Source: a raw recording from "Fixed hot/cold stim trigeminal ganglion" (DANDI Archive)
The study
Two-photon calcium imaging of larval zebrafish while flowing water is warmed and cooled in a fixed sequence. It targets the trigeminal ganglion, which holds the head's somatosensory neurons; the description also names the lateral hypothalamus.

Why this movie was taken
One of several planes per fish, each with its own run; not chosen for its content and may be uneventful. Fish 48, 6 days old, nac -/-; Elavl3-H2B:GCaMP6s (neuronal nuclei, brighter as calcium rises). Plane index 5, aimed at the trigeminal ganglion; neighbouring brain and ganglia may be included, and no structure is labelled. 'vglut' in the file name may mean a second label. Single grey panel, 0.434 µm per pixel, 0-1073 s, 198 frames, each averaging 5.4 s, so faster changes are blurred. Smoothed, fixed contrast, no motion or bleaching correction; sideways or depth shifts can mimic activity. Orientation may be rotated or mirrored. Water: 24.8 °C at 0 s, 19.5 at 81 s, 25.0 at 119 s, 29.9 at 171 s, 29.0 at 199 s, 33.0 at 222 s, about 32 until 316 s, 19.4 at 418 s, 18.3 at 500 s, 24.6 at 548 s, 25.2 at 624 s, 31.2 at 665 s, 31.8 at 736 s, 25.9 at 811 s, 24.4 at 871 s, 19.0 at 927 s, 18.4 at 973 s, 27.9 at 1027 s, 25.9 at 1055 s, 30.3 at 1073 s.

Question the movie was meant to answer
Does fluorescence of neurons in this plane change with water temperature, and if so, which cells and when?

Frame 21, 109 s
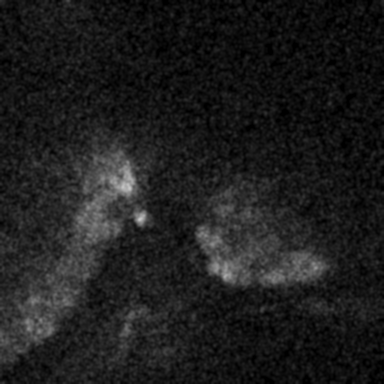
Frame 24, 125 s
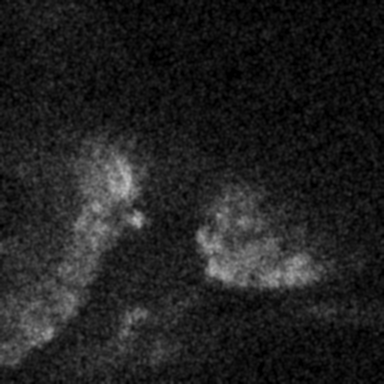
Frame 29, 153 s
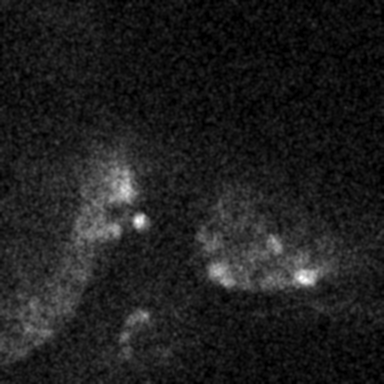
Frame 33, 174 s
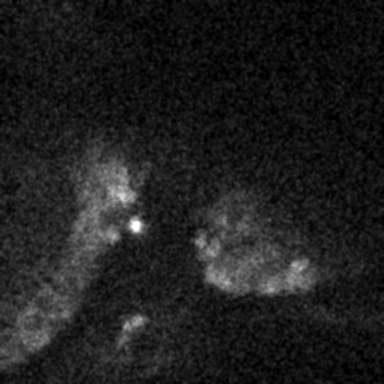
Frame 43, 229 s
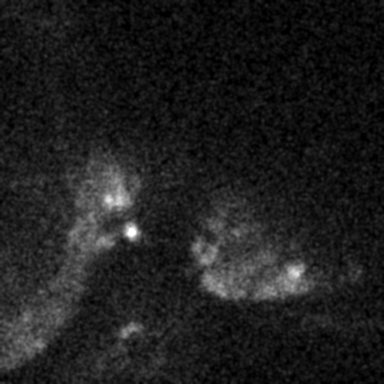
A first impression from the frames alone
Probable cold-responsive cells are silenced as soon as cold water starts to warm, in all three deep cycles. Frames: the chain is bright late in each cooling. It collapses within two or three frames of each turn to warming (82-93, 501-517, 975-986 s), while the water is still cold at the start of the loss. The band and curved mass keep position and texture, for example between 490 and 517 s. Between about 21 and 28 °C the chain is usually brighter during cooling than during warming. Established: mammalian cold receptors fire as temperature falls and go silent on rewarming. Inference: these cells sense direction of change as well as absolute cold. Warm-phase flares show that temperature is not their only driver, and the loss is fast for nuclear calcium, so a local tilt remains possible.

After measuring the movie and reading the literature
Cold-active fish cells go quiet as rewarming starts
In one zebrafish larva, a chain of four cell nuclei that glows while the water is cold or cooling lost at least half of its glow at all three turns from deep cold to warming, within about 6 to 17 seconds and while the water was still nearly as cold; whether the cells sense temperature themselves is untested.

A larval fish may need to know not only that water is cold but whether it is still cooling. Four nuclei in one larva carry a signal of that kind, though two limits come first: no static label shows that they stay in focus, and no probe at the fish shows its true temperature. Neither test can be run here.

What is seen is firm. At all three turns from deep cold to warming, 4 of 4 nuclei lost more than half of their signal, 12 of 12 cell-events, within 6-17 s and 0.3-1.9 °C. At 21-24 °C cooling was brighter than warming in 12 of 12 comparisons. The effect is confined to cold: at 26-28 °C it is absent, and of seven turns to warming only the three from deep cold silenced the chain. At 140, 199 and 624 s warming was followed by a rise, and warm flares occur. On the first cold plateau the signal sagged in all four; on the second, three partly recovered. Adaptation is thus suggested, not shown.

A late thermometer is the strongest rival. A rate-like model predicted the unseen half better than a temperature model with a free delay of 20-25 s in 10 of 10 fits, but the margin was often small, and it has one more parameter. The slow field drift trails the probe by about 20 s, which does not suggest that tissue leads it. Dye lag would work against the effect (inference).

Movement is less likely. The field drifts 9 µm over the run, but at the turns the neighbouring mass keeps its texture, the chain is bright and dark at the same position, and planes 3 and 4 do not brighten. Against this, the band softens and dims slightly. Averaging, smoothing and contrast treat both directions alike and cannot create the difference; imaging a single plane could, through a tilt.

Thirteen of 112 cold regions, in 4 of 5 other movies, were silenced at all three turns; plane 3 had none, and pseudo-turns gave none. It is a minority behaviour, present in two further fish; some plane 4 regions are probably the same chain.

The four nuclei flicker together, which suggests shared input or a small local movement. What the cells are, and whether they sense temperature, is untested.

The nearest work opened describes mouse corneal cold endings that fire on cooling, fall silent on heating and adapt. The record reports no results. What remains new is a similar pattern, below about 26 °C, in a few zebrafish cells: a new case of a known kind.

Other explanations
1. Absolute temperature with a probe reading 20-25 s late, about 18%. For: predicts unseen halves nearly as well (test R2 0.50-0.72, against 0.58-0.75 for rate). Against: loses in 10 of 10 fits, narrowly; cannot by itself give the sag on the first plateau while the water cools further. Field drift trails the probe by about 20 s (r 0.98), opposite to tissue leading the probe, but this may reflect the mount and not the fish. Test needed: a probe at the fish; not possible here.

2. Local tilt or depth shift of the chain, about 8%. For: 9 µm temperature-locked drift, joint flicker, slight band softening. Against: mass texture, equal-position test, weak link of changes to frame displacement (r 0.16), neighbouring planes, other fish. Test needed: static nuclear label; not available.

3. Direct temperature effect on GCaMP or tissue brightness, about 2%. Against: near on-off change within about 2 °C, and the mass brightens on warming.

Other, about 2%. Separately, a downstream or motor-related cell type is a question about identity, compatible with the best explanation: joint flicker and warm flares fit shared input. Untested; no behaviour trace.

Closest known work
Nearest opened: PMC4591370 (passages), recordings and a model of mouse corneal cold endings. Same: firing rises on cooling, drops to zero on heating, and adapts in steady cold. Differs: mammal, spikes in nerve endings, 33 °C baseline, known cell type. What is left as new: the similar pattern in nuclear calcium of four zebrafish cells of unknown type, acting together.

PMC7272120 (opened, passages): mouse cool-driven C-fibres suppressed by warming. Differs: mammal, skin fibres.

PMC12151342 (opened in part): zebrafish swim generation depends on the temperature derivative. Behaviour and brain models, not these cells.

PMC7468449 (opened by word search only): only a reference-list passage returned.

PMC13171105 (opened by word search only): mouse cold-selective spinal cells; the passage returned notes that Trpm8 afferents adapt.

PMC4843090 (not opened, abstract only): insect thermoreceptors excited by cooling, inhibited by warming.

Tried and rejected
- First registration script failed; rewritten.
- Depth exchange with planes 3 and 4: no brightening. No plane beyond 5 was available.
- Field position as cause: bright and dark at the same y from -12 to +4 px.
- Chance alignment: circular shifts and pseudo-turns gave none.
- Flicker as whole-field jitter: not shared by eight patches.
- Probe delay: not rejected; narrower than the rate model in 10 of 10 fits.
- General rule 'any warming silences': rejected, 3 of 7 turns only.
- Simple steady adaptation: weakened by recovery on the second plateau.
- Processing: each frame averages 13 raw frames over 5.4 s, so loss times are uncertain by about one frame and faster changes are lost. The 1.2 px smoothing mixes neighbouring nuclei slightly and could raise the correlation of touching ones. Fixed contrast and gamma 0.75 (undone before measuring) clip the three bright nuclei. A single plane flattens depth. Averaging and contrast are the same in cooling and warming, so they cannot produce the direction effect; a depth shift in one plane could. The whole run was used, not an excerpt.
- Anatomy from adjacent planes: unresolved.

